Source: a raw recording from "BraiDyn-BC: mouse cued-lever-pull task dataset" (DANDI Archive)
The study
A collection of wide-field cortical calcium recordings with behavioural measurements from 25 water-restricted, head-fixed mice over 15 sessions of learning to pull a lever after a tone for water. It was made to relate cortex-wide activity to movement and to behavioural change; the mice were also imaged at rest and under sensory stimulation.

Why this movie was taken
It is one resting-state recording, from male VG1-GC#48 (VGluT1-Cre::Ai162, 176 days), awake and satiated after training day 1. There are no tones or rewards; the lever is free to pull. GCaMP6s in excitatory neurons reports population calcium through the intact skull. Left panel: blue-excited fluorescence, fixed contrast. Right panel: blue minus violet dF/F, brighter = more active, -3.9% to +22.8%, against each pixel's 25th percentile in this clip; some vessel signal may remain. Olfactory bulbs at top, visual cortex at bottom, left hemisphere left. The excerpt is 0-59.4 s, 199 frames, 9 raw frames averaged (about 0.3 s each). Lever pulls: 7.2-7.5, 19.7, 21.9, 23.7, 27.6, 35.4, 49.6-49.8, 57.3 s. Lick contacts: 7.1-7.4, 19.7-19.9, 27.5, 33.2-33.5, 35.5, 49.5-49.8, 59.2 s. Load-sensor movement exceeds twice the session average in the 2 s bins from 22, 36, 52 and 58 s. No spatial scale.

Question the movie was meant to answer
Without task cues, how does activity across the dorsal cortex vary over time and space, and does it relate to spontaneous movements?

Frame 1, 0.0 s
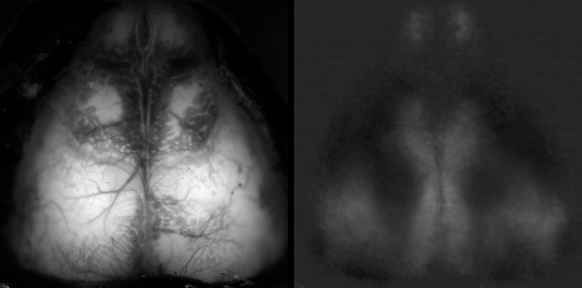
The dorsal cortex of an awake, satiated mouse is in a quiet but structured state, with excitatory neurons along the midline modestly more active than those in the territory beside them. GCaMP6s sits in VGluT1 neurons, so each pixel pools calcium from many cell bodies, dendrites and axons, weighted toward the superficial layers when light passes through skull (modelled in PMC7647397). The indicator outlasts spikes by up to a second or so, so these maps show population activity rather than spike timing. In the fluorescence panel, vessels and the midline sinus absorb light over the two hemispheres, with the olfactory bulbs in front.

Activity runs as paired strips through probable retrosplenial cortex, about 6% above its baseline, and forward into medial frontal, likely secondary motor, cortex. A second pair of patches lies posterolaterally, probably in temporal and lateral visual areas, while the presumed somatosensory-parietal cortex between them stays near baseline. The bulbs are also mildly active, perhaps with sniffing. This left-right symmetry fits known callosal coupling and shared thalamic and neuromodulatory drive. The medial pattern resembles the default-mode-like network described in resting rodents.

No pull or lick is logged at this moment, so the pattern does not accompany either, although events just before the clip are not reported. Baseline here is each pixel's lower quartile, so a region near baseline is simply in its quieter quarter, not silent.

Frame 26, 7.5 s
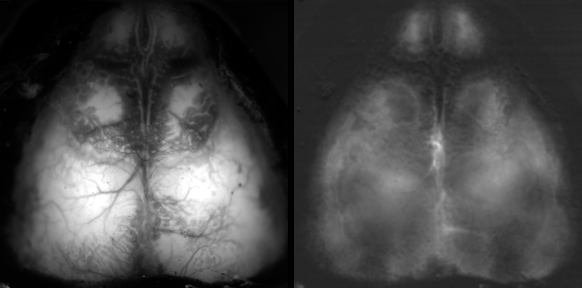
Excitatory activity passes through several distinct cortical networks before the first movement, then rises across nearly the whole dorsal cortex. The medial strips have faded by 1.2 s, as paired anterolateral frontal patches, probably anterolateral motor cortex, become active while posterior cortex falls below baseline. The frontal patches peak at 3.0 s, at about 9%, by which time weak retrosplenial, left visual and posterolateral activity has joined them. No lick is logged then, so sniffing, whisking or unlicked orofacial movement could be involved, or purely internal drive. The medial strips return most clearly at 4.8 s with probable visual cortex, stronger on the right, and fade by 5.4 s. Visual cortex then flares again alone at 6.0-6.3 s over a frontal trough, so it can switch independently of the medial network.

By 7.5 s, during the logged pull and just after the licks, the frontal patches, bulbs and lateral cortex are all up, with visual cortex lagging. The strongest paired cortical patches are probably limb somatosensory cortex, dim until 6.9 s and rising at 7.2 s. Motor commands, sensory feedback and arousal-linked neuromodulation probably combine, though this timing cannot separate them. The sharp midline and branching signal follows the sinus and its veins, so it is probably vascular rather than neuronal.

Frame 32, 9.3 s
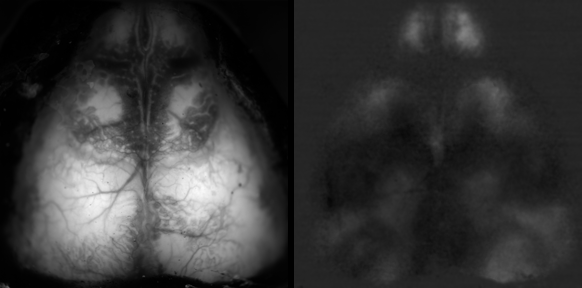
Movement-related excitation drains out of the cortex from front to back after the pull. The probable limb somatosensory patches peak at about 7.8 s, just after the lever and lick contacts end, while frontal activity is already fading. Posterolateral bands, probably temporal and lateral visual areas, strengthen by 8.4 s, then decline too, leaving the right visual territory active longest. This order could reflect sensory feedback followed by a posterior wave of arousal or corticocortical drive, although GCaMP6s decay blurs the sequence.

Frontal cortex drops below its baseline at 8.7-9.0 s, and most of the cortex is dim by 9.3 s. Reduced firing after the burst is likely, but imperfectly subtracted blood volume could deepen the dip. Paired anterolateral frontal patches then reappear within 0.3 s, too fast for blood flow alone, with no lick logged, as they were without a lick at 3.0 s. The bulbs peak near 8.4-8.7 s, about 0.6-0.9 s after the limb patches, and stay active, perhaps with sniffing.

The sharp midline signal had mostly vanished by 7.8 s. The sinus and veins brighten along their whole width while their edges move by only about a tenth of a pixel, which argues against sideways brain motion. A brief loss of absorbing blood from these vessels is more likely; haemoglobin falls early in the large draining veins when mice start to run (PMC11931294). A small change in brain height could also contribute.

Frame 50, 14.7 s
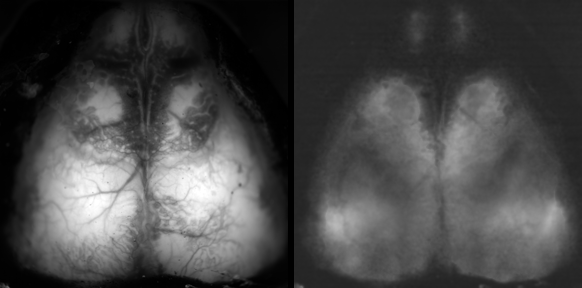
Without any logged pull or lick, the cortex moves through a sequence of network states and then activates almost everywhere. The anterolateral frontal patches persist over a deep somatosensory and posterior trough at 9.9 s, extend along the lateral cortex and peak at 11.7-12.0 s, at about 12%. Probable visual cortex joins them, stronger on the left at 11.1 s and on the right at 11.7-12.0 s. At 12.3-12.6 s the retrosplenial and medial frontal strips rise, retrosplenial cortex to about 7%, as the frontal patches fade, so the medial network can follow a frontal state directly. All of this falls by 12.9 s, and the frontal patches flare again at 13.2 s.

The bulbs fall below baseline from 10.2 to 12.3 s while frontal activity is high, which weakens my earlier suggestion that sniffing drives those patches.

Frontal activity fades by 14.4 s, when faint posterior patches lead. By 14.7 s both hemispheres have risen within a single 0.3 s step, most strongly in posterolateral, probably auditory-temporal, cortex and in medial frontal cortex. Unlike at 7.5 s, probable limb somatosensory cortex stays relatively dim, so strong limb feedback is unlikely. A shared arousal surge, an unlogged sound or facial movement could explain it. The midline sinus stays darker than the cortex beside it, favouring a calcium signal in tissue, though fine vessel outlines suggest some residual artefact.

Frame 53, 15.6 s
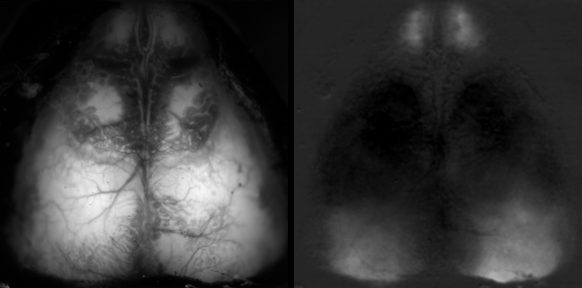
The cortex-wide activation peaks and then shuts down from front to back, leaving visual cortex active. At 15.0 s, excitatory neurons are active in medial frontal and posterolateral cortex, with activity spreading into probable visual cortex. By 15.3 s frontal activity has collapsed, except for a fading strip beside the midline, stronger on the right. By 15.6 s frontal and probable somatosensory cortex lie below baseline, while both visual territories remain active but are declining, the right more strongly.

This resembles the sequence after the pull at 7.5 s, but no pull or lick is logged here, so that order does not require lever feedback. A travelling corticocortical or thalamic wave, perhaps coupled to arousal, is plausible. Such a rapid fall suggests that many neurons reduce firing together. Delayed blood-volume absorption could deepen the undershoot.

The olfactory bulbs brighten as frontal cortex falls, as at 8.4-8.7 s, so their drive is at least partly separate, perhaps sniffing-related.

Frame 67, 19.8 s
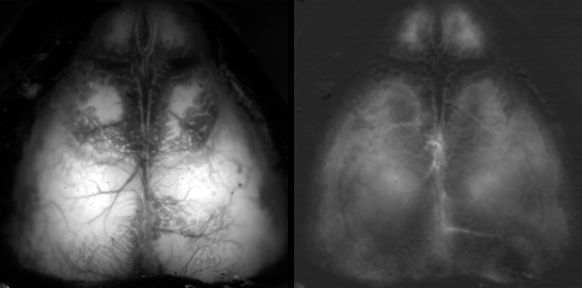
The excitatory network moves from visual to limb somatosensory to frontal activity before a second lever pull recruits most of the cortex. Visual cortex alone stays up at 16.2 s. It re-expands at 16.8 s, far more strongly on the right, with brief retrosplenial activity. The probable limb somatosensory patches join it and hold to about 18.0 s, at 7-8% on the left and about half that on the right. No pull, lick or large load-sensor movement is logged then, so these patches can activate without a pull. A small right paw or postural adjustment, or internal drive, could explain it.

The anterolateral frontal patches and a lateral band rise at 18.6 s as visual cortex falls well below baseline, about 1 s before the pull. This could be preparatory, but the same patches rose earlier without a pull. The bulbs peak at 18.0 s with the limb activity and dim as the frontal patches appear, suggesting a recurring state change, perhaps in breathing.

By 19.8 s, with pull and lick contacts just made, limb and lateral cortex are active again, as at 7.5 s. The midline sinus and veins flip from dark to bright within 0.6 s while their edges stay almost still, again suggesting a brief loss of venous blood with movement. It stays largely confined to the vessels, so it probably adds little to the limb rise.

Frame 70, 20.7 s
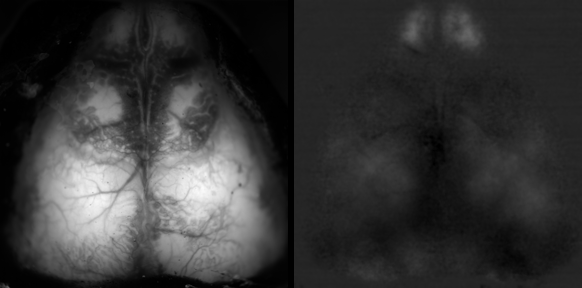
The limb-related network briefly outlasts the pull, then excitatory activity shuts down across the cortex within about 0.6 s. At 20.1 s the probable limb somatosensory patches are at their clearest, joined to a lateral band that may include mouth or whisker cortex. This follows the pull and lick contacts, as at 7.8 s, which fits touch and proprioceptive feedback, though persisting motor or arousal drive could contribute. The midline vessel signal has already vanished, so the movement-linked vascular change does not account for these patches.

By 20.4 s medial frontal and midline cortex lie below baseline and the anterolateral frontal patches have nearly reached theirs, while the limb patches linger. By 20.7 s only faint lateral activity remains, extending posterolaterally on the right. Such a quick fall for GCaMP6s suggests an abrupt drop in firing, perhaps deepened by blood-volume absorption. Visual cortex shows no strong phase in this second after the pull, so the posterior wave seen earlier is not an immediate, obligatory sequel.

The bulbs peak near 20.1 s, beside the limb patches, and fall more slowly than cortex, keeping about half their rise at 20.7 s. They may be driven by movement-linked sniffing that outlasts the pull.

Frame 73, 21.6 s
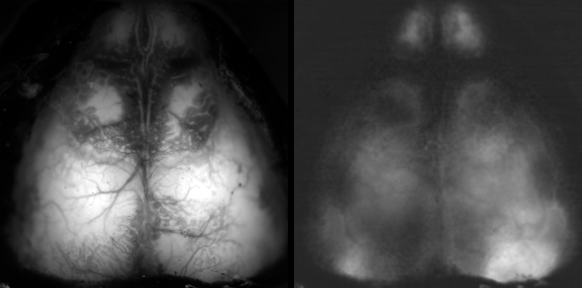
Visual cortex now leads a new surge of excitatory activity that begins before the next logged lever pull at 21.9 s. At 21.0 s only a small left posterior patch is up, while the right visual territory is still below baseline. By 21.3 s the right side has risen together with the lingering limb somatosensory patches, and by 21.6 s right visual cortex is by far the most active area, with the left rise confined mainly to a posterolateral spot.

Frontal cortex rises only weakly, so the anterolateral frontal lead seen before the 19.7 s pull is not a fixed preparatory step. Arousal, early body movement or visual input could drive this surge, but the strong right bias means a uniform arousal signal cannot be the whole cause. It could also be a delayed rebound from the previous pull, which qualifies my remark that no late visual phase followed it.

The bulbs stay active throughout, so their dimming does not accompany every frontal rise.

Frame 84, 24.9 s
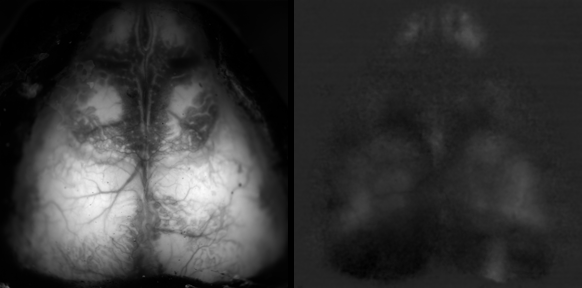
Sustained body movement probably now holds somatosensory cortex active for about 3 s, roughly twice as long as after the 7.2 s pull. Right visual cortex plateaus at the top of the display range from 21.9 to 22.5 s, spanning the 21.9 s pull, then fades as the limb patches and lateral patches, the right one probably whisker barrel cortex, stand out at 22.8-23.7 s. The load sensor reports strong movement in this bin but no licks are logged, so limb, postural or whisker feedback fits better than licking. The midline sinus shows no flash, favouring a neuronal signal.

Posterior medial, probably retrosplenial, cortex stays much lower than its neighbours, so this is not uniform arousal. The 23.7 s pull adds no obvious surge in limb cortex, showing that a pull's cortical response depends on ongoing state.

Anterolateral frontal cortex drops first, by 24.3 s, leaving parietal-lateral bands on both sides, more extensive on the right, and a focal right visual patch. By 24.9 s nearly everything has collapsed, and visual cortex is below baseline, deepest on the left, except for a small right strip. The bulbs brighten at 24.3 s, then fall with the cortex, so they do not always outlast it.

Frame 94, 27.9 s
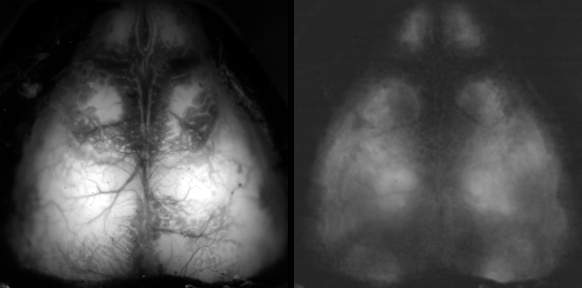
Anterolateral frontal cortex again becomes active before limb somatosensory cortex on the way into a pull, as before the 19.7 s pull. The frontal patches appear at 25.2 s without a pull or lick, at about 6%, ease slightly but stay above 4%, and climb to about 10% at 27.3 s with a lateral, possibly mouth-whisker, band, while visual cortex sinks below baseline, deeper on the right. The final climb falls in the 0.3 s that includes the 27.5 s lick and ends at the 27.6 s pull, so it cannot separate preparation from execution. The lower sustained activity over the preceding 2 s could be preparatory, but similar frontal states arose earlier without a pull.

The limb patches first activate one side at a time, left at 26.4 s and right at 27.0 s, perhaps through separate small paw adjustments. By 27.9 s both are strong and merged with lateral cortex, as expected if touch and proprioception add to motor and arousal drive. The midline sinus and veins flash at 27.6 s and are nearly back by 27.9 s while the limb patches keep rising, so this rise is probably neuronal.

The bulbs dim as the frontal patches rise, then brighten with the movement, strengthening the suspected link to breathing or state.

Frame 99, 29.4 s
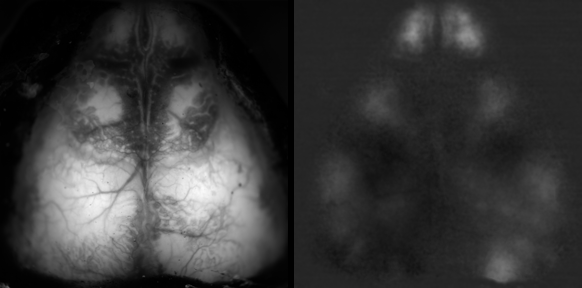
The post-movement shutdown again moves from front to back, and a new network emerges before it has finished. At 28.2 s, excitatory neurons are active across limb, lateral and right visual cortex. Frontal cortex fades by 28.5 s and sinks below baseline by 28.8 s, while the probable limb somatosensory patches persist, then dissolve into a posterolateral band by 29.1 s. With pull and lick contacts over since 27.6 s, lingering feedback and slow GCaMP6s decay could explain the limb tail, but the frontal trough suggests an active drop in firing there, perhaps deepened by blood volume.

By 29.4 s, paired anterolateral frontal patches have re-emerged within 0.3 s, with weak lateral patches and a focal right visual remnant, as limb cortex falls below baseline. No pull or lick is logged. The similar return at 9.3 s, also about 2 s after a pull, hints at a rebound or renewed orofacial drive.

The bulbs strengthen as frontal cortex falls, yet stay bright as it returns, so bulb dimming is not required for frontal activation.

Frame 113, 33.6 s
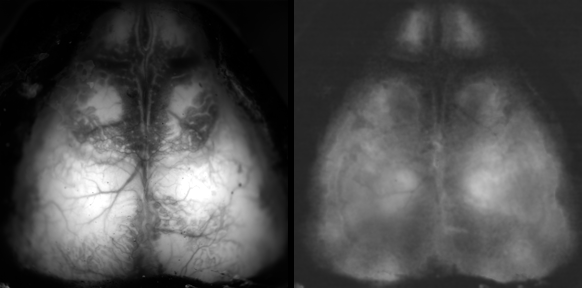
The cortex passes through a deep somatosensory trough and a frontal flare to its quiet medial network, then switches to a movement-like state around licking without a pull. At 30.0-30.3 s, lateral somatosensory-parietal cortex is well below baseline on both sides. Anterolateral and medial frontal cortex flare at 30.3 s, to about 9% anterolaterally, around this trough and fade by 30.9 s, with no pull or lick logged, so limb cortex can be quiet while motor cortex is active. Medial frontal and retrosplenial strips build by 31.5 s and are clearest at 31.8-32.1 s, with visual cortex stronger on the left, while far lateral cortex stays low. This resembles a default-mode-like network, although limb cortex beside the strips is already slightly raised.

The limb patches rise from 32.4 s, and by 33.0 s the strips have faded and anterolateral frontal patches join, just before licks begin at 33.2 s. By 33.6 s nearly the whole cortex is active, with the limb patches brightest, especially on the right. This weakens my emphasis on lever feedback: preparation, arousal or small paw adjustments accompanying licking could recruit them.

The bulbs, low through the medial phase, brighten with the licking. The midline sinus and veins flash at 33.3 s, so a movement-linked vascular change may add to the global rise, but not to the earlier limb onset.

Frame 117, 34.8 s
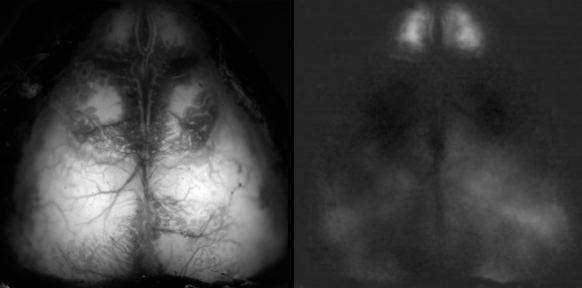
The cortex shuts down from front to back after this licking bout, just as it did after lever pulls, so the sequence follows the movement-like state rather than the lever itself. At 33.9 s the probable limb somatosensory patches and lateral cortex remain strongly active although the midline vessel flash has already gone, so most of the rise that coincided with it was probably neuronal.

Frontal excitation falls first, by 34.2 s, while the limb patches persist. They fade by 34.5 s, and by 34.8 s frontal cortex is well below baseline on both sides, leaving a posterolateral band, probably at the border of visual and temporal cortex, much stronger on the right. With lick contacts over at 33.5 s, fading sensory feedback and GCaMP6s decay could explain the limb tail. The frontal trough suggests reduced firing, perhaps deepened by blood-volume absorption, and the right bias argues against uniform arousal decay alone.

The bulbs keep brightening as frontal cortex falls, again pointing to separate, perhaps sniffing-related, drive.

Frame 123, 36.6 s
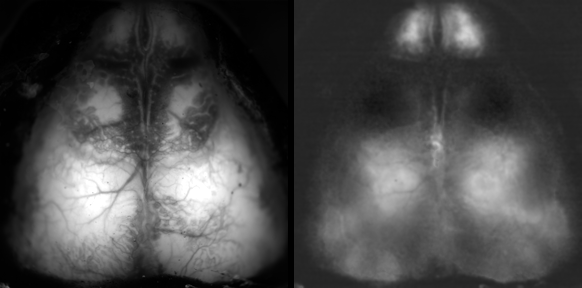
Excitatory activity passes from frontal to limb somatosensory cortex around another pull. Cortical activity is low at 35.1 s, with visual cortex already below baseline. At 35.4 s the anterolateral frontal patches flare intensely, to about 21%, with a lateral, possibly mouth-whisker, band, while visual cortex sinks deeper, perhaps through active suppression. The pull at 35.4 s and lick at 35.5 s are too close to this flare to separate preparation from execution, and no frontal lead is visible at 35.1 s.

Frontal activity then decays, reaching baseline by 36.3 s and dipping below it by 36.6 s, as the probable limb patches build steadily to about 15% at 36.6 s and visual cortex recovers. One brief pull hardly explains this sustained limb activity; the load sensor's strong movement from 36 s suggests continuing postural or paw feedback. The midline vessel signal appears at 35.4 s and persists, probably because the sinus and veins hold less blood during the movement; the simultaneous frontal trough rules out a uniform artefact.

The bulbs dim slightly with the frontal flare, then recover to about 15% as the limb patches build.

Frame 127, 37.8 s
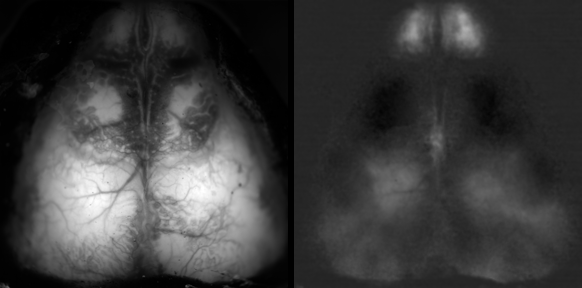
Limb somatosensory cortex holds its activity for about 2 s after the pull and then winds down while anterolateral frontal cortex stays suppressed. At 36.9 s the probable limb patches remain strong, joined by a right posterolateral band and the outer visual territories. All then decline from 37.2 s, with a steep fall by 37.8 s, leaving weak limb remnants, clearer on the left. The load sensor's 36-38 s movement bin supports continuing paw or postural feedback, as after 21.9 s, with slow GCaMP6s decay probably stretching the tail.

The frontal trough, present since 36.6 s, is deepest at 37.8 s, so strong somatosensory activity can continue without elevated frontal activity. Reduced firing is the likely cause: the violet-excited signal implied by the two panels changes there by only about 1%, so blood volume can account for a small part at most. The midline vessel signal peaks at 36.9 s and fades gradually rather than flipping off, as expected if the sinus and veins refill over seconds after a longer movement.

The bulbs also peak at 36.9 s, at about 17%, then lose roughly a third by 37.8 s while the limb patches lose about two thirds. They follow the movement-like state but decay more slowly than cortex.

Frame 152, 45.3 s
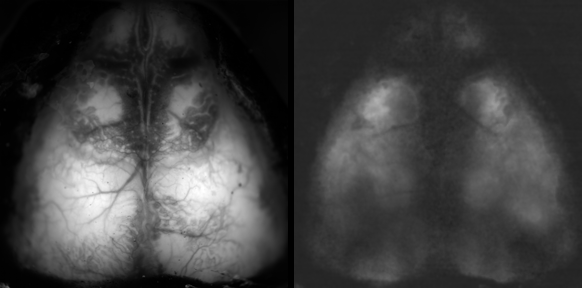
Excitatory activity swings repeatedly between frontal-lateral and limb-parietal cortex with no logged pull, lick or large load-sensor movement. Anterolateral frontal cortex recovers from its trough by 39.0 s as visual cortex falls below baseline, then flares at 39.9 s, as intensely as at the 35.4 s pull, with the lateral bands and a focal right visual patch. By 41.1-41.4 s frontal cortex is low, while the limb patches, probable retrosplenial cortex and right visual patch are active. Frontal cortex returns at 42.0 s, eases to 43.2 s, is strong again from 44.1 s and remains so at 45.3 s as medial cortex dims. Unlogged whisking, licking without contact or facial movement could drive the flares, or they could be internal. Abnormal synchronous events also favour anterolateral cortex in some GCaMP6 lines, though none were found in a related VGluT1-Cre line (PMC5604087), and nothing here tests for them.

The joint limb-retrosplenial state shows that my medial and sensorimotor networks are not strictly opposed.

The bulbs stay below baseline from about 40.5 to 44.7 s through both frontal lows and highs, weakening the link I drew between their dimming and frontal flares, and fitting the stillness of the body. The midline vessel signal fades over several seconds, strengthening the case for a slow blood-volume component after the 35.4 s pull.

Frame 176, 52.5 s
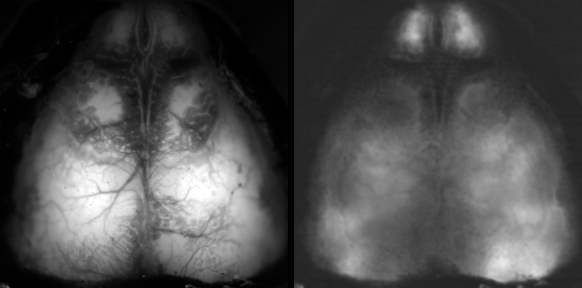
Excitatory activity passes from the frontal-lateral state into a quiet medial one, then into a broad trough, before a pull brings back limb somatosensory cortex. Frontal cortex flares once more at 45.6 s, to 14-18%, and fades by 46.8 s, without a logged event. By 47.7 s the medial frontal and retrosplenial strips are active at 4-5%, much as at the start of the recording, while the lateral sensorimotor territory and bulbs are low and both visual areas sink far below baseline until 48.3 s. The strips accompanied visual activity at 4.8 and 31.8 s, so visual cortex is not a fixed partner of this medial network. Visual cortex recovers by 48.9 s, as most frontal and somatosensory cortex goes quiet.

A small left limb focus and right visual cortex are already up at 49.2 s, before the 49.6 s pull. At 50.1 s, just after the pull and licks, the probable limb patches are strong on both sides. They dip, rise again at 51.0 s with posterolateral and visual cortex, and linger at 51.3 s over a frontal trough, the familiar front-to-back order. By 52.5 s activity is broad again, strongest in right visual cortex, with no pull or lick logged; the load sensor's strong movement from 52 s suggests postural movement plus arousal, though the right bias needs something more.

The bulbs stay strongly active from 50.1 s through both frontal trough and recovery, probably reflecting sustained sniffing.

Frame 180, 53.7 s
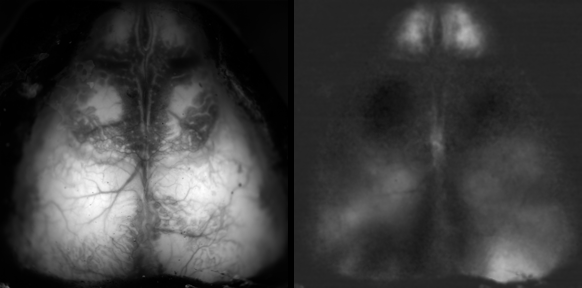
Body movement without a lever pull or lick now produces the same front-to-back shutdown seen after pulls, further separating that order from lever feedback. Excitatory activity peaks at 52.8 s across the probable limb, parietal and posterolateral cortex, with right visual cortex strongest, while medial, probably retrosplenial, cortex rises less than half as much. The paired limb patches are clear through 53.1 s, which fits postural or paw feedback during the load sensor's 52-54 s movement bin, although that bin is too coarse to show when movement stopped.

Anterolateral frontal cortex, never strongly active here, sinks to baseline by 53.4 s and below it by 53.7 s, deeper on the left, leaving a left parietal-posterolateral band and a focal right visual patch as left medial visual cortex goes dark. That asymmetry suggests local visual or thalamocortical drive on top of shared arousal. The midline vessel signal persists while cortex falls, so blood volume has not yet settled and may contribute to the troughs.

The bulbs reach their strongest activity of the recording so far at 53.1 s, about 20%, just after the cortical peak, then lose over 40% by 53.7 s. They follow the movement-like state with a short lag rather than ignoring the cortical fall.

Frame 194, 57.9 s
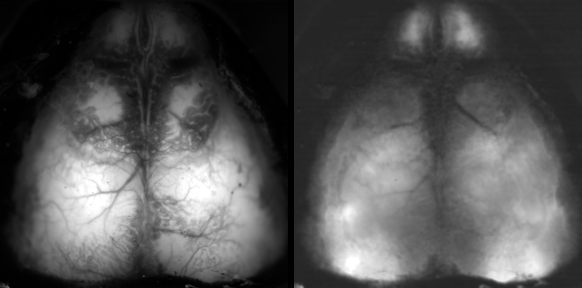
The cortex passes through a frontal state and a quiet posterior one, then activates almost everywhere after a pull. Paired anterolateral frontal patches return by 54.3 s as visual cortex sinks below baseline, deeper on the left. By 55.2 s the trough has moved to the probable limb somatosensory patches, perhaps because firing drops as movement ends. Posterior visual cortex recovers by 55.8 s, with weak retrosplenial activity.

The limb patches rise modestly at 56.7-57.0 s, to about 6%, before the 57.3 s pull and while the load sensor is quiet, so a small paw adjustment or preparation could precede the pull. At 57.3 s, as the pull is logged, limb and lateral cortex are only modestly active and frontal cortex is not leading, so the frontal lead is not obligatory. By 57.9 s excitation is intense in limb, posterolateral and visual cortex, weaker frontally and medially. No lick is logged, so licking is not needed; feedback, arousal and body movement could combine, although the load sensor's large movement is binned from 58 s. The dark midline sinus favours calcium, though sharp vessel edges suggest some motion or blood-volume change.

The bulbs fall to baseline, then rise with the surge. The earlier midline vessel signal fades over seconds, favouring blood volume there.

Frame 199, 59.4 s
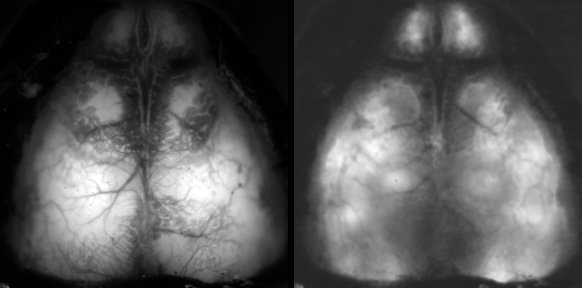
During a sustained movement-like state, the balance of excitatory activity now shifts from back to front rather than frontal cortex failing first. Visual and left posterolateral cortex peak at 58.2 s, close to the top of the display range, and then fade to between half and three quarters of that, while anterolateral frontal cortex rises to about 11% by 58.2 s and stays active with lateral, possibly mouth-whisker, cortex to 59.4 s. That frontal rise precedes the lick at 59.2 s by about a second, so it could include orofacial preparation. The clip ends before any shutdown, so how this state terminates is unknown.

The probable limb somatosensory patches peak at 58.5-58.8 s. The left side resolves into separate foci, perhaps including forelimb and hindlimb, which fits paw or postural feedback in the load sensor's strong-movement bin. Medial posterior, probably retrosplenial, cortex stays far lower and dims, arguing against uniform arousal. A midline vessel signal grows gradually, suggesting blood volume or motion there.

The bulbs keep brightening. Across the recording, limb somatosensory cortex is strongly active on both sides only around logged pulls, licks or large load-sensor movements, whereas frontal, visual and medial states often arise without any. The bulbs follow limb and posterolateral cortex by about 0.3 s and do not follow the frontal patches.

